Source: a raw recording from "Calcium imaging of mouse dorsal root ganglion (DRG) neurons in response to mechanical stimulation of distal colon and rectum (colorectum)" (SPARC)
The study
The authors image mouse dorsal root ganglia (DRGs) ex vivo, still connected to the colorectum, to characterise responses of colorectal sensory neurons to mechanical stimuli (distension, mucosal shear) and chemical stimuli, and locate these neurons among thoracolumbar and lumbosacral ganglia.

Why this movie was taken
It is one of many recordings in a survey across mice, ganglia and stimuli, not chosen for its content. It shows an L6 DRG of mouse 20200129 (female, 15.5 weeks, saline group). VGLUT2 neurons express GCaMP6f, which brightens as calcium rises. The file name indicates mucosal shear (fluid flow along the colorectal lining); "lyr3" may mean a focal layer, but this is not stated. Top: widefield fluorescence, reduced in size. Bottom: same field, aligned, showing local rise over baseline relative to surroundings (black none, white 4%), lightly smoothed; it hides field-wide changes, and focus shifts, movement, debris or dust can also light it up. 175 frames, 0 to 34.8 s, one in 12 of 2100 kept, so brief events may be missed. Stimulus onset and scale are not recorded. Few neurons in a ganglion serve the colon.

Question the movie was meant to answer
Do any neurons in this ganglion change their calcium signal during mucosal shear, and if so, which and when?

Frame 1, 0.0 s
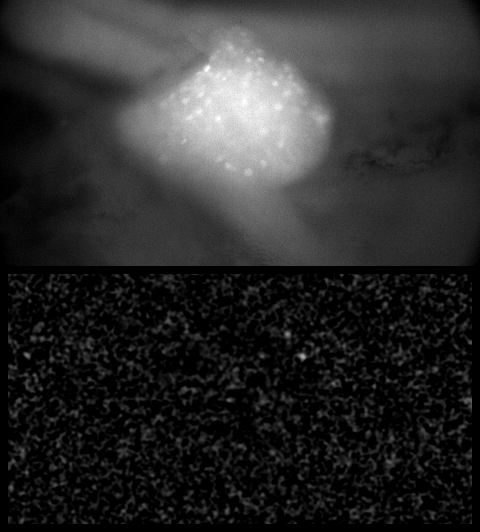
The L6 ganglion holds the cell bodies of sensory neurons whose axons split, one branch running to peripheral targets and the other to the spinal cord. Only a few of these neurons, under 10%, supply the colorectum [PMC6513768]. VGLUT2 marks glutamatergic neurons, which include most DRG afferents, so many somata carry GCaMP6f whatever organ they serve. The ganglion appears as a swelling between paler nerve or root trunks, with scattered somata standing out against a haze of out-of-focus neurons below.

Fluid sliding over the mucosa should deform afferent endings in the colorectal wall and open mechanosensitive channels. If spikes follow and invade the soma, voltage-gated calcium channels open and GCaMP6f brightens. In DRG somata imaged this way, one spike usually adds more than 3% and clears within 1 to 2 s, so spikes up to about 4 Hz stay separate while faster firing blends into a raised level [PMC6513768]. A bright soma at rest may simply hold more sensor, so only a change counts as a response.

The ganglion looks mostly quiet now. Two neighbouring spots along one flank, in a region with visible somata, already sit slightly above baseline. They may be neurons with ongoing or recently ended activity, though slow drift or a focus shift could do the same. Because stimulus onset is unknown, they cannot yet be attributed to shear.

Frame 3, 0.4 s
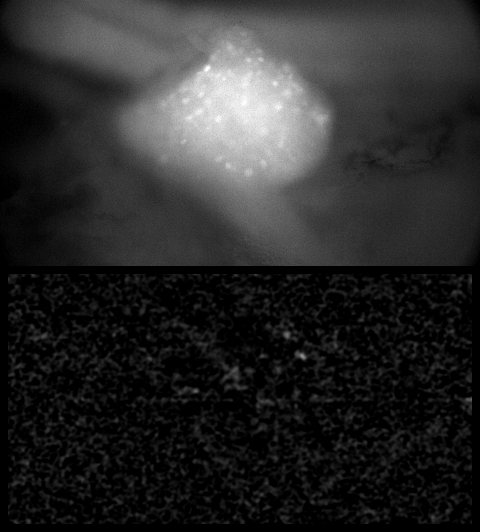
No neuron has begun a clear new response. Of the two flank spots, the one nearer the ganglion's tip stays raised through 0.4 s, while the outer one has already lost about a quarter of its rise. If these are neurons, the first has its calcium held up, by continued firing or by slow clearance through pumps and mitochondria after earlier spikes, and the second may be clearing calcium. Less than half a second is too short to separate this from a focus shift.

A faint, irregular patch emerges near the middle of the ganglion by 0.2 s and persists. It is broader than one soma and lacks a cell-like outline, so a slight tissue shift or refocusing of the crowded, hazy neurons there is more likely than one cell firing; blurred activity in deeper neurons is possible. A weak signal beside somata on the opposite flank, hinted at earlier, is fading. Colorectal afferents recruited by shear should show discrete, soma-sized rises, and none is evident yet.

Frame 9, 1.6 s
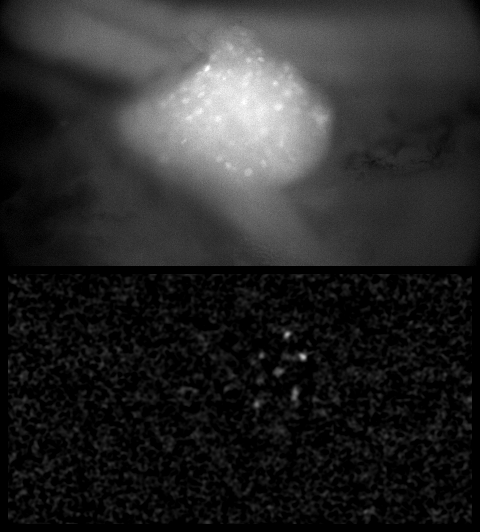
Several soma-sized sites in one half of the ganglion are now rising slowly. A site inward of the two flank spots, coinciding with a visible soma, strengthens from about 0.6 s, as does one farther along the same side. Another, deeper in the ganglion, becomes clear around 1.2 s. The original pair also brightens, especially the outer one, which weakens the earlier idea of a fixed offset.

If these are neurons, repeated spikes may be adding calcium faster than pumps clear it. A single burst would normally lift GCaMP6f faster than this ramp, although the staggered starts suit separate cells. However, few neurons here supply the colon, and so many neighbours rising by only a few percent on one side could equally mean that tissue is tilting slowly into focus. The broad central patch has largely faded, fitting a passing shift better than sustained firing. Shear-evoked activity is possible but unproven.

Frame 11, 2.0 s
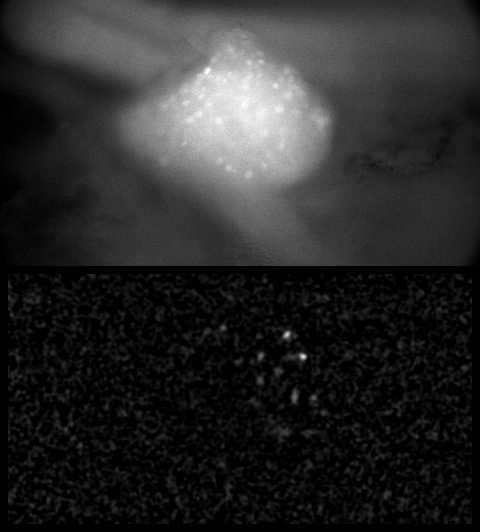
The raised sites no longer change together, and the whole ganglion has just jumped. Both original flank spots stay high, the inner one brightening slightly, and the elongated site farther along that side persists. Meanwhile, the site just inward of the pair dims, and the deeper one that became clear at 1.2 s falls almost to background. Weak new signals appear beside the elongated site and on the opposite flank.

If these are neurons, the two fading cells may have stopped firing and be clearing calcium, while the flank pair keeps receiving enough spikes to hold its calcium up. Falls over 0.4 s are compatible with GCaMP6f decay. Such mixed directions fit a single uniform tilt less well, but between 1.6 and 1.8 s the ganglion shifts abruptly by about 1% of its width. Because alignment corrects sideways movement but not depth, somata could be entering or leaving focus, and the opposite-flank signal appears at the same moment. The flank pair keeps its place in the aligned tissue through this shift, making dust fixed in the optics unlikely. It remains the best candidate for real activity, still without a demonstrated link to shear.

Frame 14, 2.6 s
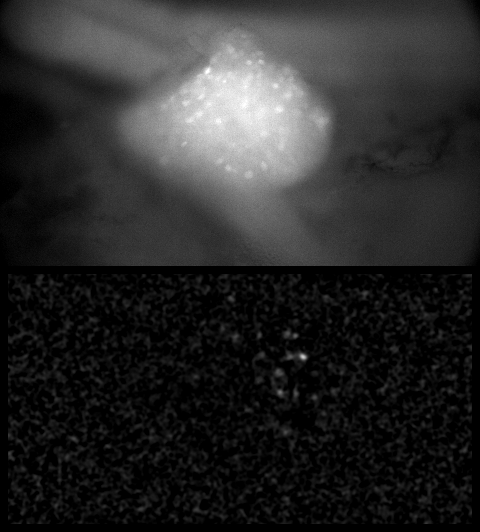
The flank pair has parted company. The neuron nearer the ganglion's tip loses most of its signal in about 0.6 s, while its partner stays nearly as high as before. If both are neurons, the first has probably stopped firing and is clearing calcium, a fall slow enough for GCaMP6f, and the second still receives enough spikes to stay loaded.

Tissue movement is now harder to dismiss. As the first site fades, it breaks into two small dots, and by 2.4 to 2.6 s a ring with two brighter points forms just deeper than a soma that is already bright at rest. That soma makes one of the two points; it is the cell inward of the pair that rose from 0.6 s. A calcium rise should fill the cell body, so a ring is more likely light spreading through slight defocus, and the ganglion is still creeping after its jump. This weakens my 2.0 s argument, since focus change can raise some sites and lower others. The elongated site dims too. The steady partner remains the best candidate, but nothing here shows a fresh, shear-locked onset.

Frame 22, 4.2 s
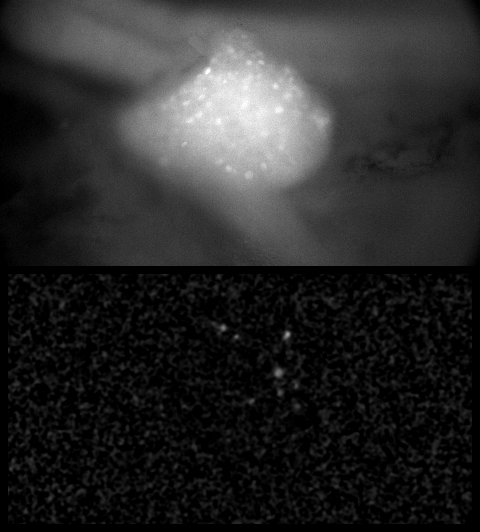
The neuron I called the best candidate has lost its rise, and a cell on the opposite flank now shows what look like separate spikes. The steady flank partner drops sharply between 2.8 and 3.2 s and is gone by 4.0 s. If firing had held its calcium up, spiking has probably stopped, and this fall is compatible with GCaMP6f decay. The site nearer the tip, which had broken into dots, returns between 3.6 and 4.0 s as one compact spot, as a renewed burst might.

On the opposite flank, the outer of two neighbouring sites brightens at 3.0 s, sinks, and brightens again at 4.2 s in the same place. Its first rise takes under half a second and most of it clears in about 0.6 s, a timing that a single spike can produce in these somata [PMC6513768]. Its inner neighbour rises and falls once, more slowly, and a streak trails from the pair, so some sway is also possible.

One point of the former ring grows from about 3.2 s into a soma-sized disc on the resting-bright neuron, the cell that rose at 0.6 s and dimmed by 2.0 s. That looks like a filled cell body, although refocusing could also turn a ring into a disc. A shear response remains unproven.

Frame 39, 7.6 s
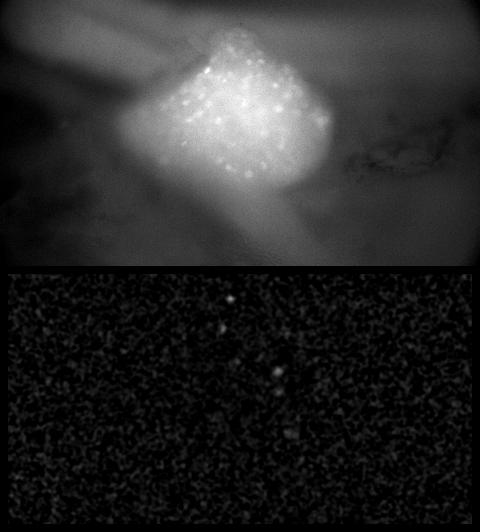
One neuron now stands out for persistence: the disc on the resting-bright soma stays raised from 4.2 to 7.6 s, while most other signals come and go. Sustained firing could hold its calcium up, with influx balancing pump clearance, but a small lasting focus offset would also give a plateau. Its shape stays compact, so the former ring looks more like a passing state. A weaker neighbour deeper in the ganglion mostly persists alongside it.

The renewed flank signal nearer the tip lasts through 4.8 s and is gone by 5.4 s, as are both opposite-flank sites. The outer opposite-flank neuron was already sinking from its 4.2 s peak and the ganglion barely shifts here, so separate endings fit at least as well as a shared movement. That neuron brightens quickly again at 6.0 to 6.2 s and clears by 7.0 s, another likely spike. A deeper interior neuron gives a similar brief rise at about 6.0 s.

At the ganglion's tip, a compact site appears by 6.8 s and strengthens by 7.6 s. This is a fresh onset, possibly a neuron starting to fire, though it climbs more slowly than one spike would make it and its link to shear remains unknown.

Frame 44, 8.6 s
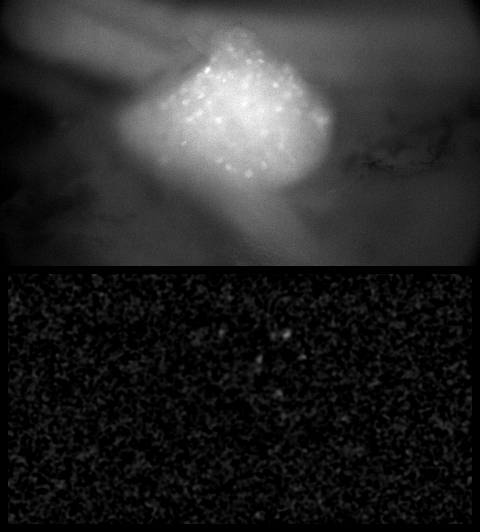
The ganglion jumps, and the two strongest candidates lose their signals almost together. Between 7.4 and 8.0 s the tissue shifts by about 0.7% of its width, opposite to the move at 1.6 to 1.8 s. Two other shear recordings of this ganglion contain a jump in the same direction, so flow switching on may be tugging the preparation, but no stimulus record confirms this. The disc on the resting-bright soma fades from 7.8 s and is hard to detect by 8.4 s, and the tip site dims over the same period. GCaMP6f could decay this fast if both neurons stopped firing, but well-separated cells falling together during a jump suggest a small change in tissue depth. This weakens my reading of the tip site as a fresh onset.

The disc's deeper neighbour stays weakly raised through 8.6 s, so it did not simply share its partner's fate. The outer opposite-flank neuron rises quickly again, peaks at 7.8 s and clears over about a second, much as it did before the jump, so it does not look newly driven by flow. By 8.6 s the flank site nearer the tip has returned. It could be a neuron starting a burst, but it must persist to count. No cell is yet tied to shear.

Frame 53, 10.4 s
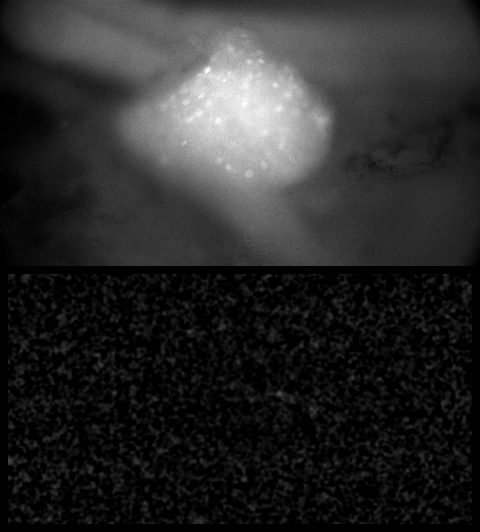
The ganglion falls almost silent by 10.4 s, at least partly as separate cells clear calcium. The flank site nearer the tip peaks at 8.8 s, is clearly weaker by 9.2 s and lingers faintly to about 9.8 s. This could be a brief burst followed by clearance, since GCaMP6f returns to baseline within 1 to 2 s in these somata [PMC6513768], but it did not persist as I required.

Two small cells show briefer rises at fixed places: the deeper interior neuron peaks at 9.0 s and the outer opposite-flank neuron at 10.0 s, and both have cleared by 10.4 s. Another interior site dims around 9.2 s and returns by 9.8 s, and the tip site reappears faintly from 9.6 s. Nearly all are gone by 10.4 s. The tissue only creeps back slowly after its jump, with no new shift at 10.4 s, so a sudden return to baseline depth is not needed, although slow settling may contribute.

One weak interior spot, deeper than the former disc, lasts throughout, although from 9.6 to 10.0 s an irregular patch beside it blurs its outline. If the 7.6 s jump marks flow starting, near-silence three seconds later argues against many visible cells firing steadily through it. No sustained shear response is evident.

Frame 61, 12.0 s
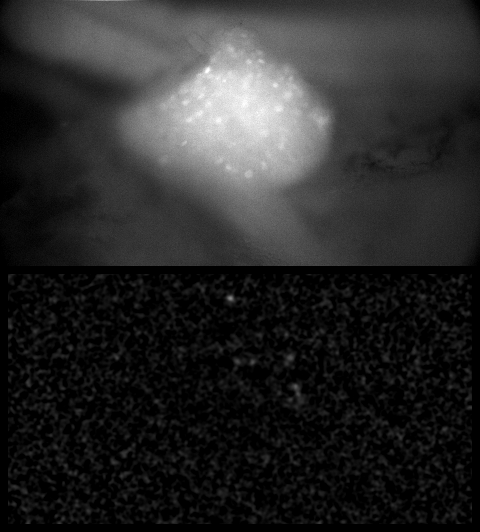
A neuron at the ganglion's tip may have started firing again: a compact, soma-sized site there is absent at 11.4 s, clear by 11.8 s and brightest in the ganglion at 12.0 s. A rise over about 0.6 s suits GCaMP6f reporting a short burst, better than the slow ramps seen near the start. It lies at the tip site that rose around 7 s and again, faintly, near 9.8 s, so this may be another burst from one cell, or the same soma returning to a favourable focus.

The deeper interior neuron gives one more brief rise at 10.8 s. Other sites argue for caution. An interior pair and a site near the original flank appear at 11.0 s, nearly vanish by 11.4 s and return by 12.0 s, more like shared tissue sway than separate neurons. The persistent interior spot lasts to 11.4 s, then an elongated patch lights nearer the original flank instead, which is unlike one filling soma. The tip cell must stay raised to count, and nothing ties it to shear.

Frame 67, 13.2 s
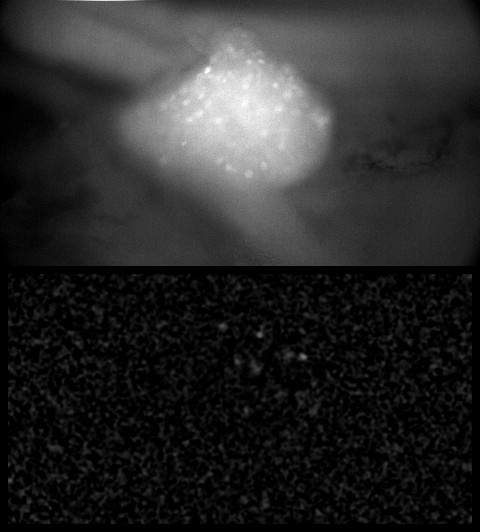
The tip neuron fails the persistence test: its signal holds through 12.2 s, weakens by 12.4 s and is gone by 12.8 s. A short burst followed by calcium clearance within 1 to 2 s would fit, and it is at least the third brief rise at or near this spot, but a soma drifting through focus would look similar.

As it fades, other sites take over. Two compact spots appear farther in from the tip, one from 12.8 s and the other by 13.0 s. The second is the outer opposite-flank neuron, brightening again after about two quiet seconds, and the deeper interior neuron also rises briefly at 12.4 s; these quick returns at fixed places suit repeated spikes. On the original flank, signal spreads outward from 12.4 s until the outer member of the first pair is bright again by 13.0 s. Meanwhile the elongated patch deeper in disperses and one of the interior pair smears into an irregular patch. Calcium should fill one cell body, not spread across its neighbours, so tissue motion probably contributes there. None of these changes is linked to shear.

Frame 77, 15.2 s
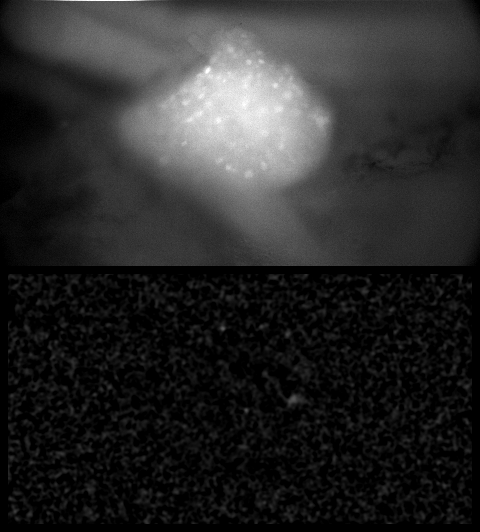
The outer opposite-flank neuron keeps giving separate brief rises rather than a sustained response: its 13.0 s signal clears by 13.6 s and a new one appears at 15.0 s, still visible at 15.2 s. Its more interior companion is faint by 13.6 s and lost by about 14.2 s. The outer member of the original flank pair lasts longer, peaking around 13.4 s and weakening by 14.2 s. A burst of about a second followed by GCaMP6f decay could explain it, but the haze trailing beside it suggests displaced tissue.

Deeper in, the interior neuron that has been giving brief rises brightens again around 13.8 to 14.0 s. It appears within a small arc beside a compact bright spot; the arc is gone by 14.6 s, while the spot persists through 15.2 s, so neighbouring cells differ. A broader patch toward the original flank then builds from 14.6 s and is the brightest site at 15.2 s. It lies over hazy tissue without a sharp soma and has an uneven, streaked edge. Blurred firing from a deeper neuron is possible, but a slow shift in depth is more likely. No shear-evoked neuron can be identified yet.

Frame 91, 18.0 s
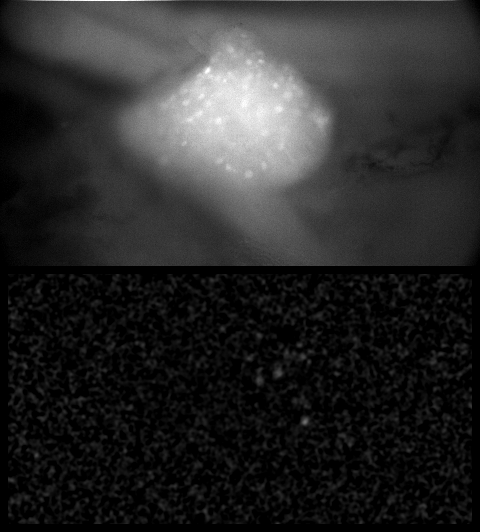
The resting-bright soma brightens again and is now the best candidate for sustained activity; it is the same cell that stayed raised until the jump at 7.6 s. Its compact rise appears by 15.6 s, is strongest around 16.0 s and stays raised, weaker and less evenly, through 18.0 s. A quick rise and slow decline fit a burst loading the soma with calcium, then clearance or thinning spikes. At about 2.4 s it outlasts one spike's signal, so repeated spikes would be needed, and small depth changes at a bright soma could mimic it.

Its surroundings still look like moving tissue. The broad patch from 15.2 s shrinks, briefly strengthens and fades to a trace without becoming a soma, and the outer site of the original flank pair flickers. The flank soma nearer the tip falls below its usual brightness from about 16.6 s, leaving a smooth patch with no rise at all, so cells there dim as others brighten.

The outer opposite-flank neuron gives another brief rise at 17.4 s. A weaker neighbour of the bright soma is visible from 17.6 s, and a compact site toward the ganglion's margin sharpens between 17.6 and 18.0 s. Both are too new to judge, and none is tied to shear.

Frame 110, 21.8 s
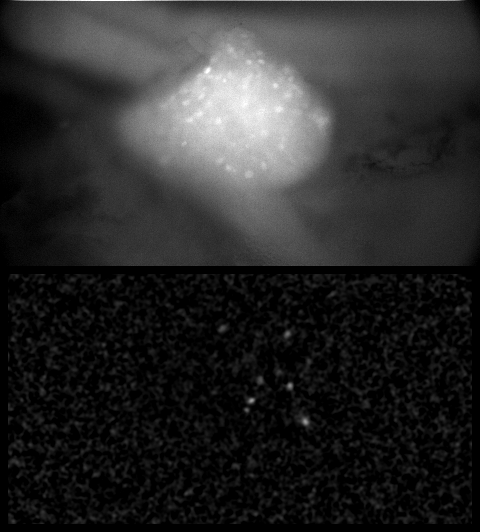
A neuron toward the ganglion's margin now gives the steadier signal, while the resting-bright soma quietens. That soma strengthens again at 18.6 to 19.2 s, then fades through 20.6 s to a trace. Renewed spikes followed by calcium clearance would fit, extending this episode to about five seconds.

The marginal site dims at 18.4 to 18.6 s, returns by 19.0 s, peaks around 20.0 to 20.8 s and remains raised at 21.8 s. Its compact, soma-sized shape suits a firing cell whose calcium entry is balancing clearance. However, it lies over haze without a sharp resting soma, and by 21.8 s a faint smear trails from one side, so a small depth shift remains possible. A second compact site, between these two, appears by 18.8 s and climbs unevenly.

Two small cells behave more like neurons firing single spikes. The outer opposite-flank neuron peaks at 19.0, 20.2 and 21.6 s and the deeper interior neuron at 19.0, 20.0 and, most strongly, 21.6 s. They brighten by about 2% within 0.2 to 0.4 s and mostly sink again within a second, as GCaMP6f does after a spike. The flank site nearer the tip also begins to return by 21.8 s. None can be linked to shear.

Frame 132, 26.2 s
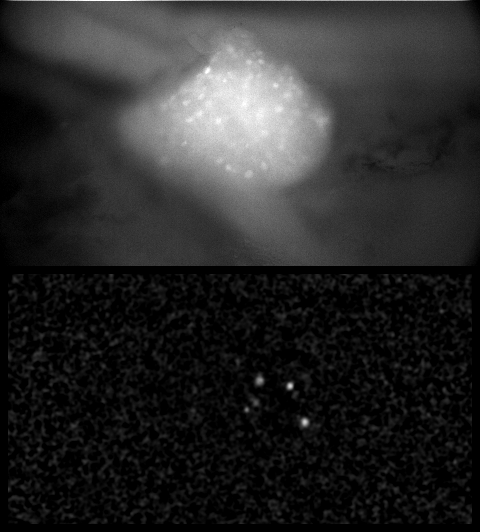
Two neurons now carry the most sustained signals in the recording: the marginal cell, raised since about 19.0 s, and the compact cell inward of it, raised since 18.8 s. The inner one stays fixed and soma-sized and climbs gradually, reaching its strongest at 26.2 s. Spiking too fast for separate signals could build such a level, but no spike-sized steps are seen, so slow depth drift is an equal possibility. The marginal cell weakens and smears at 22.6 to 24.0 s, then tightens into a bright spot by 26.2 s; calcium filling one soma would not smear sideways, so some refocusing probably contributes.

The flank site nearer the tip brightens by 22.4 s, stays high to 24.0 s and is lost by 24.8 s. A burst followed by calcium clearance and GCaMP6f decay would fit, and the compact cell's steadiness argues against one uniform tissue shift. The interior neighbour first seen at 17.6 s grows from 24.0 s.

Below it, the deeper interior neuron fades by 22.6 s and flashes again at about 24.6 and 25.6 s, beside a smaller spot that stays lit. The outer opposite-flank neuron rises at 23.4 and 25.2 s. Quick rises and decays at fixed places suit spikes better than motion, but no onset can be tied to shear.

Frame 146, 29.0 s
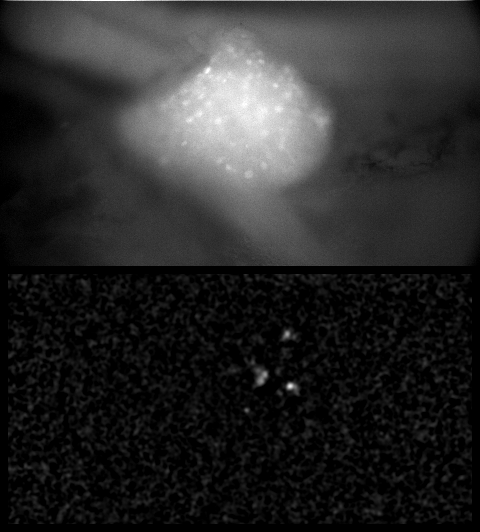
The two neurons with the longest signals separate. The marginal cell, raised since about 19 s, weakens from 26.6 s, stretches out by 27.6 s, is only a trace at 28.0 to 28.6 s and is lost by 29.0 s. If it had been firing, spikes have probably stopped and pumps are clearing its calcium; a decline over about two seconds allows for this, but the stretching suggests that a depth shift contributes. The inner cell holds its place and stays bright, so its raised level now spans about ten seconds and did not depend on its neighbour. Continued spiking could sustain it, although a faint smear comes and goes on one side.

The interior site that had been growing does not resolve into one soma. It broadens into a lobed patch by 29.0 s, better explained by shifting tissue or several blurred cells than by one neuron filling with calcium. The outer opposite-flank neuron flashes at 26.8 s and then stays dark to 29.0 s, and the deeper interior neuron flashes weakly at 27.8 s. The flank site nearer the tip reappears from 28.8 s, too new to judge. Shear remains unlinked to any cell.

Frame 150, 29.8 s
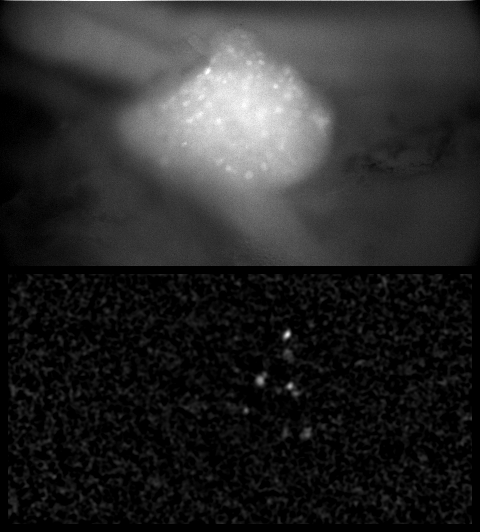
The flank neuron nearer the tip may be starting to fire again: its site brightens step by step from 28.8 s and tightens into one compact, slightly elongated spot, the brightest by 29.8 s. Spikes adding calcium faster than pumps clear it could produce this climb over about a second, but sharpening while brightening is also what a soma coming into focus would do.

The ganglion jumps at 29.4 to 29.6 s, by about 0.3% of its width and opposite to the jump at 7.6 s. Two other shear recordings of this ganglion show the same pair of jumps, also about 22 s apart, so this may be flow switching off. The flank neuron's rise began before it. The inner cell, raised for ten seconds, dims as the tissue moves and leaves a second weak spot beside it. Slower firing would let its calcium fall, though that split and the timing suit movement better. The interior patch contracts to a nearly soma-sized disc with a small side lobe, so my 29.0 s reading that it would not resolve into one soma was premature; refocusing remains likely.

Two diffuse patches appear toward the margin from 29.2 s, and another beside the brightening neuron. Such scattered, simultaneous changes favour a small tilt or depth shift, with no demonstrated shear response.

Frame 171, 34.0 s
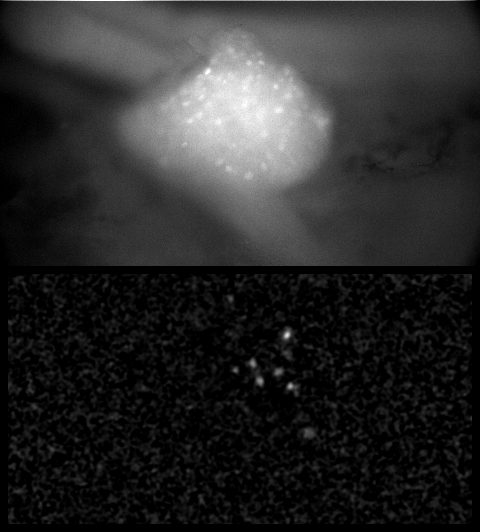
A neuron beside the interior disc now gives the most spike-like signal of the interval. It brightens by about 3% within 0.2 s at 31.2 s, sinks over one to two seconds, and repeats at 33.2 to 33.4 s. In DRG somata imaged this way, a 3% rise within 200 ms was the rule used to accept a GCaMP6f response [PMC6513768], and drifting focus would hardly give such a sharp rise and slow fall twice. If flow stopped with the jump at 29.5 s, this firing came afterwards.

The flank neuron nearer the tip is still bright after five seconds. It dims at 30.2 to 31.0 s, regains its full brightness by 31.6 s, holds it to about 33.4 s and eases by 34.0 s. Two bursts would fit. The interior disc and the inner cell do not dip with it, so a uniform depth shift is unlikely, though local sway could still move one soma through focus.

The inner cell stays raised at the same site, now for about 15 s, although the weak spot beside it comes and goes. The disc turns lobed at 32.6 s, then looks single again, which suits refocusing of adjacent cells. The resting-bright soma, dark for most of the last ten seconds, rises again from 33.6 s. The outer opposite-flank neuron is silent. Shear remains unlinked to any neuron.

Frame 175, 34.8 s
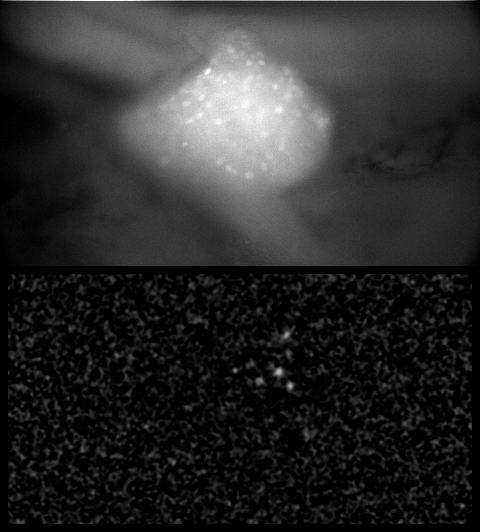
The recording ends with the resting-bright soma brightening once more. This cell, between the interior disc and the inner cell, strengthens from 34.4 s and is the brightest by 34.6 to 34.8 s. Repeated spikes could load it with calcium, but just over a second is too short to show that it persists, and its earlier rises at the same place were lost partly as the tissue moved.

The flank neuron nearer the tip dims from 34.4 s and narrows into an oblique streak. Clearance after firing fits the fall, but the streak suggests tissue movement. The neuron beside the disc keeps sinking from its 33.4 s peak, as GCaMP6f does when calcium clears. The inner cell splits into two spots at 34.4 to 34.6 s, then looks compact again, keeping its site for about 16 s. The disc weakens and the marginal patch fades; noise is greater at 34.8 s, so the faintest losses are uncertain.

The inner cell has the longest signal, but its slow climb without separate steps is weaker evidence of firing than the quick rises and decays of the outer opposite-flank neuron, the deeper interior neuron and the cell beside the disc. No neuron here is a demonstrated shear responder: stimulus onset is unrecorded, and none of these cells began firing with an abrupt tissue shift that could mark flow.

